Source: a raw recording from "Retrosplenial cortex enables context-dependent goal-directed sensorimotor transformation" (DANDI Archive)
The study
Thirsty head-fixed mice learn to lick for water within 1 s of a brief single-whisker deflection, but only in one of two alternating background noises; licking after a tone is always rewarded. The authors ask how context changes cortical activity between sensation and movement. Some sessions aim a blue laser at one cortical site per trial, to excite inhibitory neurons in VGAT-ChR2 mice or as a light-only control.

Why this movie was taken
One of many recordings; a calcium-insensitive control, mouse PB195, probably without ChR2. Marker tdTomato (line inferred): changes reflect blood, movement or stray light, not calcium. One widefield panel of left dorsal cortex through the skull; anterior right, lateral up, midline at bottom; top right corner outside the brain. Grey scale is dF/F, -2.8% (black) to +7.1% (white), minus each pixel's 25th percentile; no haemodynamic or motion correction. Pixels 27.8 µm; single cells unresolved. 200 frames, 0.1 s apart, each averaging 5 raw frames. Four 5 s trials are joined, so the picture jumps at 5, 10 and 15 s. Pink noise (whisker rewarded). Laser 1-2 and 6-7 s (no stimulus, no lick response; control site just off left edge), 11-12 s (x 94%, y 46%) and 16-17 s (x 49%, y 60%). Whisker deflections at 11.0 and 16.0 s; first licks ~11.6 and ~16.7 s, both with water.

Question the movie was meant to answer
Without a calcium signal, what brightness changes, if any, accompany the laser, whisker deflection and licking, and where?

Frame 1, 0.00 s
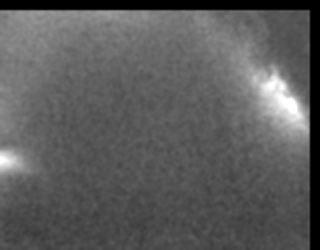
The system is the left dorsal cortex of an awake, thirsty mouse, viewed through the skull. In mice generally, a whisker deflection reaches barrel cortex via brainstem and thalamus; activity then spreads to secondary somatosensory and whisker motor cortex, and frontal tongue-jaw areas help drive licking. Active tissue also draws in blood, usually over about a second, while licking and body movement can shift the brain and change blood volume faster. Here tdTomato fills cells but does not sense calcium, so neural activity can alter its signal only indirectly, mainly through haemoglobin absorbing light. The test is whether laser, whisker deflection or licking produces changes that could pass for calcium responses.

No stimulus has been delivered in this trial, and the laser is due at 1 s. Most of the cortex sits at a fairly even, low level, slightly higher posterolaterally, with no discrete sensory or motor focus. Two places are already well above their baselines: a ragged strip along the anterolateral brain margin and a compact spot at the posterior edge. The strip's confinement to the margin suggests movement or a vessel shifting against the edge. The spot lies near the off-field control site, but no laser is scheduled now, so stray light, movement and blood all remain possible.

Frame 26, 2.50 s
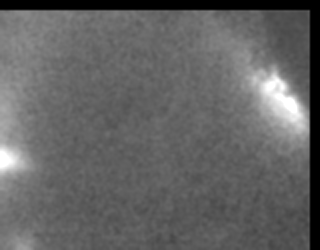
The cortex brightens broadly by a small amount, with no whisker deflection and no lick response. It first dims slightly by 0.7–0.8 s, most clearly along the lateral and posterolateral cortex, then rises from about 0.9–1.0 s to a peak about 1.3% higher centrally at 2.1 s. It has begun to fall by 2.5 s but is still raised after the scheduled laser period. Because tdTomato does not report calcium, this slow rise more likely reflects less absorption by blood, through a fall in blood volume or a change in oxygenation, though small movement could contribute. The area outside the brain hardly changes, which argues against uniform stray light. The rise starts close to laser onset, but one trial cannot separate a laser effect from spontaneous vascular drift.

A faint, discrete patch at the posteromedial edge strengthens between 0.8 and 1.1 s, bracketing laser onset. The same edge was already swinging before the laser, darkest at 0.3 s, and the patch weakens briefly at 1.9 s yet remains at 2.5 s. Laser light limited to 1–2 s cannot explain that behaviour; a vessel or tissue shift is possible. The posterior spot, already present before the laser, strengthens modestly, while the anterolateral strip keeps its shape. No whisker sensory or motor focus emerges.

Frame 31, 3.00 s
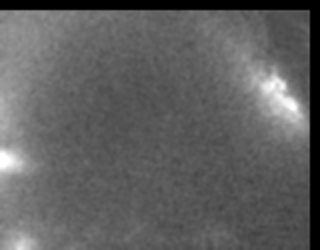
The brain probably shifts or tilts briefly under the skull, since opposite margins of the cortex change in opposite directions within a few tenths of a second. The posteromedial patch fades by 2.7 s, turns darker than its surroundings at 2.8 s along with a wider band of medial cortex, then returns by 3.0 s. Meanwhile the anterolateral strip strengthens at 2.7–2.9 s and falls below its earlier level by 3.0 s. A vascular response to neural activity would normally be slower and would not flip a small edge patch this quickly. A breath, a postural movement or a pulse of venous pressure could do so, but the movie does not show which.

The patch is therefore unstable rather than persistently raised, which strengthens the vessel-or-tissue-shift reading. Central cortex also loses some of its earlier broad rise, while posterolateral cortex stays higher, as slow blood drift could produce. No laser or whisker stimulus occurs here, so these changes arise spontaneously.

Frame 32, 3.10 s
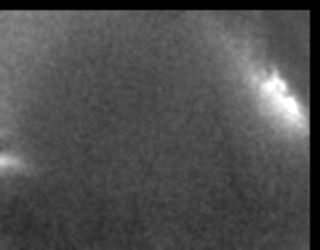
The brain probably shifts or tilts again, repeating the pattern at 2.8 s: within 0.1 s the anterolateral strip strengthens and widens while the posteromedial patch vanishes into a darker band of medial cortex. The posterior spot now joins in, losing much of its intensity and narrowing to a thin wedge, and the nearby posterior cortex dims too. The corner outside the brain barely changes, so a uniform lamp fluctuation is unlikely.

Opposite changes at the front and back fit sharp-edged tissue or vessels sliding across fixed pixels; local blood responses to neural activity are usually slower. The spot's rapid fall, with no laser scheduled, makes movement its likelier source here than stray laser light. The return of this state about 0.3 s after the last would suit breathing, which often runs at a few cycles per second in awake mice, but two occurrences do not establish a rhythm.

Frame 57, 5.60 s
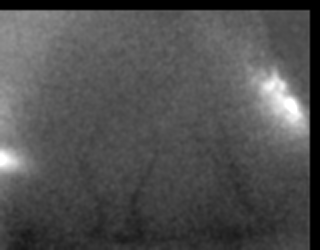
Two processes now seem to overlap: movement at the cortical margins and slower changes in blood. Between about 3.2 and 3.9 s central cortex brightens by about 1%, nearly as much as around the first laser period, although no laser or stimulus is given. This supports spontaneous vascular drift for both rises.

Before the trial join, the tissue probably shifts again. The posterior spot and posteromedial patch recover by 3.5–3.9 s, then both fade by 4.4 s. The spot is reduced to a faint streak by 4.5 s and stays faint to 4.9 s, while the anterolateral strip reaches its strongest. With no laser scheduled, these swings further weaken stray light as the spot's source.

The step to 5.2 s crosses into a new trial, so it is not a response. Strip and spot are then both strong, so they do not always move oppositely; a single rigid tilt is too simple.

Medial cortex is already dark as the new trial opens and darkest near 5.4 s, and thin dark branches converge toward the midline, resembling veins draining to the sagittal sinus. Vessels darkening without obvious bright partner edges suggest more blood or less oxygen in them, although a small shift could contribute. They begin to lighten by 5.6 s. This precedes laser and whisker stimulus, so it is spontaneous or carried over from before the trial.

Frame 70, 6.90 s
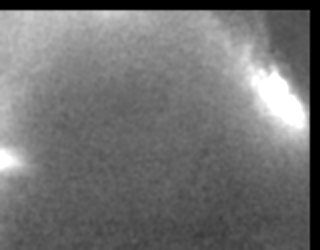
The cortex brightens again without whisker input or a lick response. This probably reflects blood absorbing less of the tdTomato light, with movement superimposed. Medial cortex lightens and the vein-like branches largely fade by 5.8–6.0 s, so recovery begins before the laser can act. Central cortex stops rising at about 6.2–6.3 s and even dips slightly by 6.5–6.7 s, with the laser still scheduled on. The lateral and posterolateral cortex keeps brightening instead, mostly by 6.7–6.9 s, while the corner outside the brain changes little.

The anterolateral strip strengthens to 6.2 s, falls back at 6.5 s, then surges until much of it exceeds the display range. That reversal under a supposedly continuous laser suits tissue moving at the margin better than steady stray light. The lateral edge brightens in the same step as the strip, so movement probably contributes there too. The posteromedial edge also flickers, darkening at 6.0 and 6.7 s, whereas the posterior spot shows no clear step near laser onset despite lying beside the control site. As in the first trial, brightness rises around the laser period; a laser contribution remains possible, but the early start favours ongoing vascular drift.

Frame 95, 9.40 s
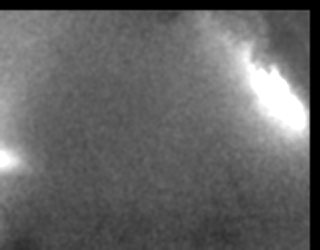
The cortex dims after the laser period, probably through a brief movement followed by blood returning and absorbing more of the tdTomato light. Central and medial cortex are brightest at 7.3–7.4 s, after the scheduled laser end at 7.0 s. At 7.4 s the anterolateral strip loses about a third of its signal for 0.1 s, and at 7.5 s it recovers while the posteromedial edge turns dark and medial cortex drops. Opposite changes at the two margins this fast suit a tissue shift. Central cortex then declines unevenly to lows at 8.5 and 9.0 s, more as a vascular change would. Laser light leaking into the camera should stop promptly at laser-off, so it explains neither step. In other work, blue light dilates cortical arterioles even without opsins (PMC5290324), so a delayed laser effect is possible. However, similar medial darkening came before the laser near 5.4 s, so spontaneous drift remains likely.

The posteromedial edge stays dark and the lateral edge darkens by 9.0 s. Both partly recover by 9.4 s, which suits vessels or shifting tissue there. The strip widens sharply again between 9.0 and 9.4 s without laser, whisker input or a lick response. That surge shows the strip does not need laser light to brighten, and points to movement at the margin. The posterior spot weakens from 7.4 to 9.0 s and then partly recovers, so it follows the posteromedial edge more than the strip.

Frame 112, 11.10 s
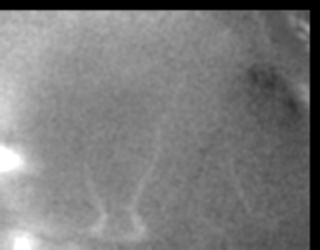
The brain probably moves abruptly just after whisker deflection and laser onset, both at 11.0 s, on top of an earlier vascular brightening. Across the trial join at 10.0 s, the weaker anterolateral strip is not a response. Within the new trial, central cortex brightens by about 1.4% from 10.2 to 10.9 s, before any stimulus, which suits blood absorbing less light.

At 11.0 s a small bright patch and fainter streaks appear at the anterolateral brain edge and just outside it, beside the laser target, while the strip itself is still bright. Their appearance with laser onset, before the tissue moves, suggests scattered laser light. Between 11.0 and 11.1 s the strip then switches from saturating to darker than its surroundings, while the posterior spot, posteromedial patch and midline vein endings strengthen. Added laser light cannot explain a darkening, so movement is the likelier cause of this step.

Vein-like branches now stand out bright near the midline, the reverse of 5.6 s, so these veins probably hold less blood, or a shift exposes brighter tissue. Licking has not been registered yet; a whisker-evoked startle or lick preparation is possible. No discrete barrel-cortex focus appears, as expected without a calcium sensor; in other work, tdTomato control mice likewise showed no clear response to a brief whisker stimulus (PMC8285666).

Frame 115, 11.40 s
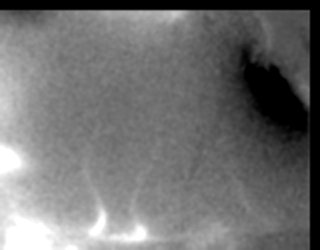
The brain probably keeps shifting or tilting after the whisker deflection, with blood draining from medial veins as a possible second contribution. The anterolateral margin darkens step by step from 11.1 to 11.3 s, then drops below the display range over a much wider area by 11.4 s. Meanwhile, the posteromedial patch expands, mostly by 11.2 s, and the vein endings near the midline brighten while their lateral branches fade. The lateral edge splits into a bright stretch and a dark posterior corner, and the posterior spot holds steady.

Such uneven, opposing edge changes suit movement better than one vascular response. Light-evoked dilation near the laser site could darken tissue, but is usually slower than this last 0.1 s jump. The streaks outside the brain fade with the laser still scheduled on, so movement probably shapes them. The small bright patch at the brain edge beside the laser target persists as a sliver, even though the strip next to it darkens, which keeps scattered laser light likely there.

The first lick is still about 0.2 s away, so startle, postural adjustment or early jaw movement could drive the shift. In a calcium recording, this could pass for frontal suppression with midline activation.

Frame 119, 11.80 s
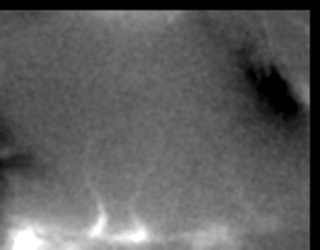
The brain probably shifts again as licking begins, with the posterior margin now moving most. The posterior spot, steady at 11.4 s, starts to shrink by 11.5 s, is only a faint streak at 11.6 s, about when the first lick is registered, and reverses to a dark wedge by 11.8 s as nearby posterior cortex dims. Jaw and tongue movement start before lick contact, so they could drive this, but a postural change is equally possible. Blood entering the tissue would rarely reverse so sharp an edge this fast.

The anterolateral dark area widens slightly to 11.6 s, then shrinks clearly between 11.7 and 11.8 s with the laser still scheduled on. That quick recovery further weakens light-evoked dilation as its main cause.

The vein endings near the midline stay bright throughout, so reduced blood there, or a lasting displacement, outlives these faster swings. Central cortex dims only mildly, and no discrete sensory or frontal focus accompanies the lick.

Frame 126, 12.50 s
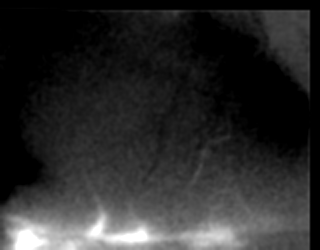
Blood probably fills much of the cortex now, absorbing more tdTomato light while movement continues at the margins. Central cortex dims progressively from about 11.8 s, by some 2.5% at 12.5 s, with lateral cortex dimming too, roughly a second after the whisker deflection and half a second after the first lick. Part of the fall comes in a 0.1 s step at 12.5 s, together with the posterior edge, so movement adds to it. A central vein branch that was faintly bright at 11.9 s turns dark by 12.5 s. The corner outside the brain dims much less, by about 0.6%, which argues against a falling lamp as the main cause. Widespread dilation following arousal or licking would fit.

The bright sliver at the brain edge beside the laser target disappears between 11.9 and 12.1 s, with scheduled laser-off at 12.0 s, so it was probably scattered laser light. The anterolateral dark area nearby grows from 11.9 s, past laser-off. A slow light-evoked dilation is therefore possible again, although the dimming reaches far beyond the laser site.

Movement better explains the posterior edge: the spot returns at 11.9 s beside a dark partner, then drops below range between 12.4 and 12.5 s. A thin anterior vessel with paired bright and dark edges also suggests displacement. The midline vein endings stay bright, so lasting displacement now seems likelier there than reduced blood.

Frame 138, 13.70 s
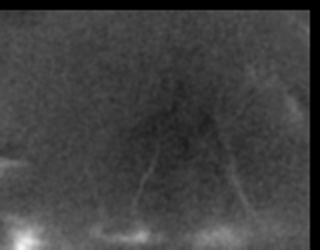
The brain probably settles back toward its earlier position, while the central cortex stays filled with blood. The anterolateral dark area persists about 1.5 s past laser-off, shrinking modestly at 13.1 s, then vanishes between 13.5 and 13.7 s. Such an abrupt end suits movement, so the light-evoked dilation I reopened at 12.5 s is unlikely to be its main cause. The midline vein endings dim at the same two moments, recovering in between, which supports displacement there. The posterior dark area instead collapses between 12.9 and 13.1 s, and its remnant becomes a bright streak by 13.7 s, so the margins again do not move as one rigid piece.

Central cortex is darkest near 12.6 s, regains little by 12.8 s and then stays low until 13.6 s, leaving a darker central patch. Lateral and posterolateral cortex brighten from about 12.9 s, through less blood or movement near the edge. The medial stretch of the central vein branch turns from dark to bright, through less blood or a small shift, while thinner branches farther lateral remain dark. The mouse may have finished drinking or relaxed its posture, but the movie cannot show this.

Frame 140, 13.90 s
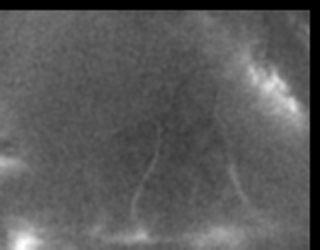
The anterior brain margin probably continues its return toward the position it held before the whisker deflection. The anterolateral strip, barely visible at 13.7 s, brightens sharply by 13.8 s and strengthens further by 13.9 s, reaching a little over half its pre-stimulus level. The laser has been off for almost 2 s and no new stimulus is scheduled, so a postural or jaw movement is a likely cause. The posteromedial patch and midline vein endings change much less, so the margins are still moving unequally.

Central and lateral cortex also brighten within these 0.2 s, the centre by about 0.9%, and the dark central patch lightens while the corner outside the brain changes less. Falling blood volume alone would usually be slower, so tilt or a quick pressure-driven loss of blood may contribute. The central vein branch stays bright as the tissue around it recovers. In a calcium recording, the strip could pass for late frontal activation after reward.

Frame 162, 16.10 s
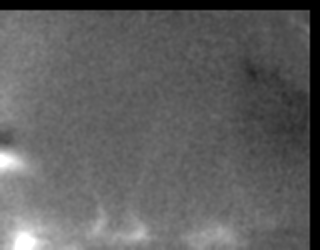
The brain probably shifts again around the second whisker deflection, and this time the laser is aimed at central cortex. In the previous trial the margins had kept moving: by 14.2 s the anterolateral strip exceeds the display range and the posterior spot reverses to a dark wedge, which deepens to the trial's end, without a stimulus.

After the trial join, the strip strengthens to 15.4 s but weakens by 15.7 s. At 15.7–15.8 s the posterior spot flashes bright and at 15.7 s the posteromedial patch strengthens, but the spot is gone again by 15.9 s. This brief opposing shift therefore comes and goes before the deflection and laser at 16.0 s. By 16.1 s the spot and patch are bright again and the strip has become a dark area, much as at 11.1 s. Because the laser is now far from it, local light-evoked dilation is not needed to explain this darkening.

The mouse was thus already shifting, and a startle or lick preparation may add the larger step. Central cortex brightens slightly, but neither the laser target nor barrel cortex shows a clear focus, and the first lick is still about 0.6 s away.

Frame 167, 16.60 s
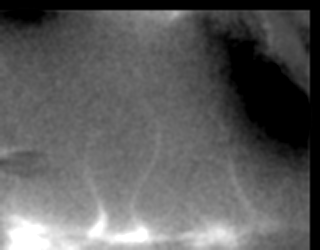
The brain probably makes much the same sequence of shifts as at 11.1–11.8 s, as the mouse moves from whisker deflection to licking. The anterolateral margin falls below the display range by 16.3 s, spreads at 16.4 s, barely changes at 16.5 s and spreads again by 16.6 s. The posteromedial patch and midline vein endings brighten mostly by 16.2 s. The posterior spot persists until 16.5 s, then collapses by 16.6 s, just before the first registered lick, so early jaw and tongue movement could drive this last step.

The laser now targets central cortex, yet the margins respond alike, which ties the pattern to stimulus-and-lick behaviour rather than to laser position. Both trials included laser light, however, so a startle to the flash remains possible. A central vein branch brightens near the target, but so do branches elsewhere, through less blood or displacement. A thin anterior vessel briefly shows paired bright and dark edges at 16.4 s, favouring displacement there. Barrel cortex shows no discrete focus.

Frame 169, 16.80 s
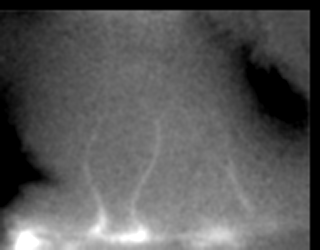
The brain probably tilts abruptly just after the first registered lick, with the posterior margin moving most. Little changes up to 16.7 s beyond the posterior spot's thin remnant gaining a darker partner. By 16.8 s, the posterior edge drops below the display range over a broad area, while the anterolateral dark area shrinks and the posteromedial patch and lateral bright stretch weaken. Simultaneous, opposing changes within 0.1 s suit movement; blood volume rarely changes this fast.

The same combination accompanied the first lick at 11.7–11.8 s, though with a smaller posterior change. Its return with the laser aimed elsewhere ties it more closely to licking, through jaw, tongue or postural movement. The laser is still scheduled on, so its switching off is not the cause.

The central vein branch stands out slightly more near the laser target, but the posterior branch also extends, so a local laser effect is not needed. Central cortex shows no discrete focus. In a calcium recording, the posterior loss could pass for lick-related suppression.

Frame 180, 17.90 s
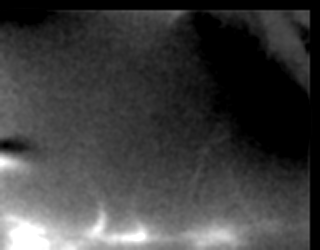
Blood probably fills much of the cortex again, as in the previous trial, but movement contributes more to the dimming this time. Central cortex is brightest at 16.9 s, falls by about 1.7% by 17.2 s, holds until 17.6 s, then falls by a further 1.4% by 17.8 s and stays low. The dimming begins about a second after the deflection and shortly after the first lick, broadly as before. Each fall coincides with a jump at the margins, which blood volume alone would rarely match, although the lasting low level suits refilling. Lateral and posterolateral cortex instead swing down and up, so their changes look more like movement. The central and posterior vein branches lose their brightness by 17.7–17.9 s, as refilling or displacement would produce. No dark focus forms at the laser target; a slight local brightness there, about 0.25%, fades within 0.1 s of scheduled laser-off, but a vein crosses the target, so laser light and vessel changes cannot be separated.

Movement better explains the posterior edge, whose dark area shrinks, regrows, and repeats this before the bright spot returns with a dark partner by 17.9 s. Licking or breathing could drive these swings. The thin anterior vessel's paired edges at 17.2–17.7 s also indicate displacement, which probably helps extend the anterolateral dark area.

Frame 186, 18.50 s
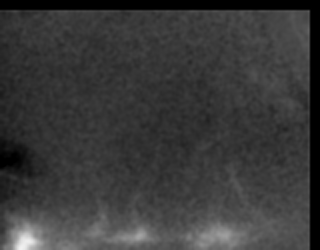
The anterior margin probably settles back toward its earlier position while blood still fills the cortex, so the two processes partly separate here. The anterolateral dark area holds until 18.1 s, then retreats from its lateral and medial ends and is gone by 18.5 s. The dark lateral corner and its bright neighbour also fade, while the midline vein endings dim unevenly. Central cortex is darkest at 18.1 s and regains only about 0.6% by 18.5 s, and the posterior edge darkens further, so widespread blood clearance cannot explain the much larger recovery at the anterior margin. In the previous trial, too, central cortex stayed low until the margin recovered. Laser-off was over a second earlier, making it an unlikely trigger.

The posterior margin has not settled: its bright-dark pair nearly disappears at 18.1 s, returns, turns mostly dark at 18.3 s, weakens, then darkens again by 18.5 s. Continued licking or breathing could drive these reversals, but mice commonly lick at 6–8 Hz, too fast for 0.1 s frames to follow.

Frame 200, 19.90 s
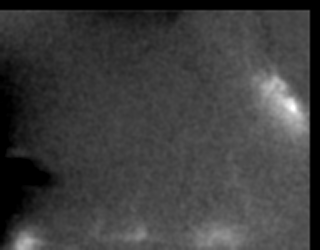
The brain probably shifts into a new position and holds it, rather than settling back fully. The anterolateral strip reappears by 18.6–18.7 s and strengthens to about 19.2 s, nearing its level just before the deflection, then persists. Meanwhile, the posterior dark wedge enlarges and merges with a dark posterior margin, and the lateral edge darkens. Such opposing, lasting changes suit a changed posture, perhaps after drinking. The previous trial also ended with a bright strip and dark posterior wedge, well after laser-off. Blood could add to the softer, slower posterior dimming, but hardly explains the wedge's sharp border.

Central cortex lightens modestly by 18.8–19.0 s and stays somewhat lighter despite a small dip at 19.4 s, as partial blood clearance would allow. The midline vein endings weaken.

Across these trials, the largest signals lie at the margins and accompany stimulus, licking and recovery, but also arise spontaneously. Barrel cortex forms no discrete focus, and the only patch that clearly follows the laser is the small one at the brain edge beside the frontal target at 11.0–11.9 s. In a calcium recording, the margins could therefore mimic frontal or posterior responses.

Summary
The left dorsal cortex of this thirsty mouse carries tdTomato, which cannot sense calcium, so its brightness probably follows blood absorbing light and tissue moving under the skull. In the two trials without whisker input, the cortex brightened broadly around the laser periods (0.9–2.1 and 5.5–7.4 s). The second rise began before the laser, and similar rises came without it (3.2–3.9 and 10.2–10.9 s). The margins also flickered spontaneously (2.7–3.1, 4.4–4.8, 7.4–7.5 and 9.0–9.4 s), sometimes within 0.1 s, suggesting movement.

In both whisker trials, the anterolateral strip turned dark 0.1 s after the deflection and deepened (11.1–11.4 and 16.1–16.4 s), while midline vein endings and a posteromedial patch brightened. In the second, a brief, similar shift came earlier, at 15.7–15.8 s. Around the first lick the posterior spot collapsed, then its edge darkened (11.5–11.8 and 16.6–16.8 s). Central cortex dimmed next (11.8–12.6 and 16.9–17.8 s), probably as blood volume rose, although in the second trial it fell in fast steps that movement must share. The strip later returned (13.8 and 18.6 s), probably through changes in posture.

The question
The movie answers partly. Without a calcium signal, large changes still accompany whisker deflection and licking, mainly at the anterolateral, posterior and midline margins; 11.8 and 16.6 s show them against 0.0 s. Widespread dimming follows about a second after deflection. Barrel cortex forms no discrete focus. One small bright patch at the brain edge, beside the frontal laser target, appears at 11.0 s and goes at laser-off, so it is probably scattered laser light; the other targets show nothing as clear. Laser without whisker input coincides only with broad brightening and a stronger strip (6.9 s), not the dark strip.

Other recordings favour licking-related movement over laser or whisker input. This mouse shows the same dark strip with no laser, while four whisker-plus-laser trials without licking gave no consistent darkening. In a second control mouse, seven licking trials darkened this margin before the first lick, including tone trials and one unstimulated lick. These few trials, and the lack of body video, still prevent a clean separation.

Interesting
1. Different margins move at different stages: the anterior one about half a second before the first lick, the posterior one near it. The brain may tilt or deform as the mouse braces and moves its jaw; chewing and licking are known to be strong drivers of brain movement (PMC12119086), and trained mice move tongue and jaw ahead of licking (PMC8285666). I am fairly confident of movement, less of its cause. Face and body video, image registration, and trials with a whisker miss or free water would test this.

2. Central cortex dims about a second after deflection in both whisker trials, and vein branches lose their brightness. Arousal or licking may dilate vessels widely; in the second control mouse, dimming also followed tone trials and unrewarded licks. Confidence is moderate, because movement contributes and blue light can dilate arterioles without opsins (PMC5290324). Haemoglobin imaging at two wavelengths, with pupil tracking and no-laser trials, would separate these.

3. The margins switch state twice about 0.3 s apart without a stimulus (2.8 and 3.1 s), and the posterior edge reverses repeatedly after licking. Breathing could rock the brain or change its venous pressure. Confidence is low, because no clear rhythm stands out in the quiet trials; recording respiration and licking alongside the unaveraged frames would test it.

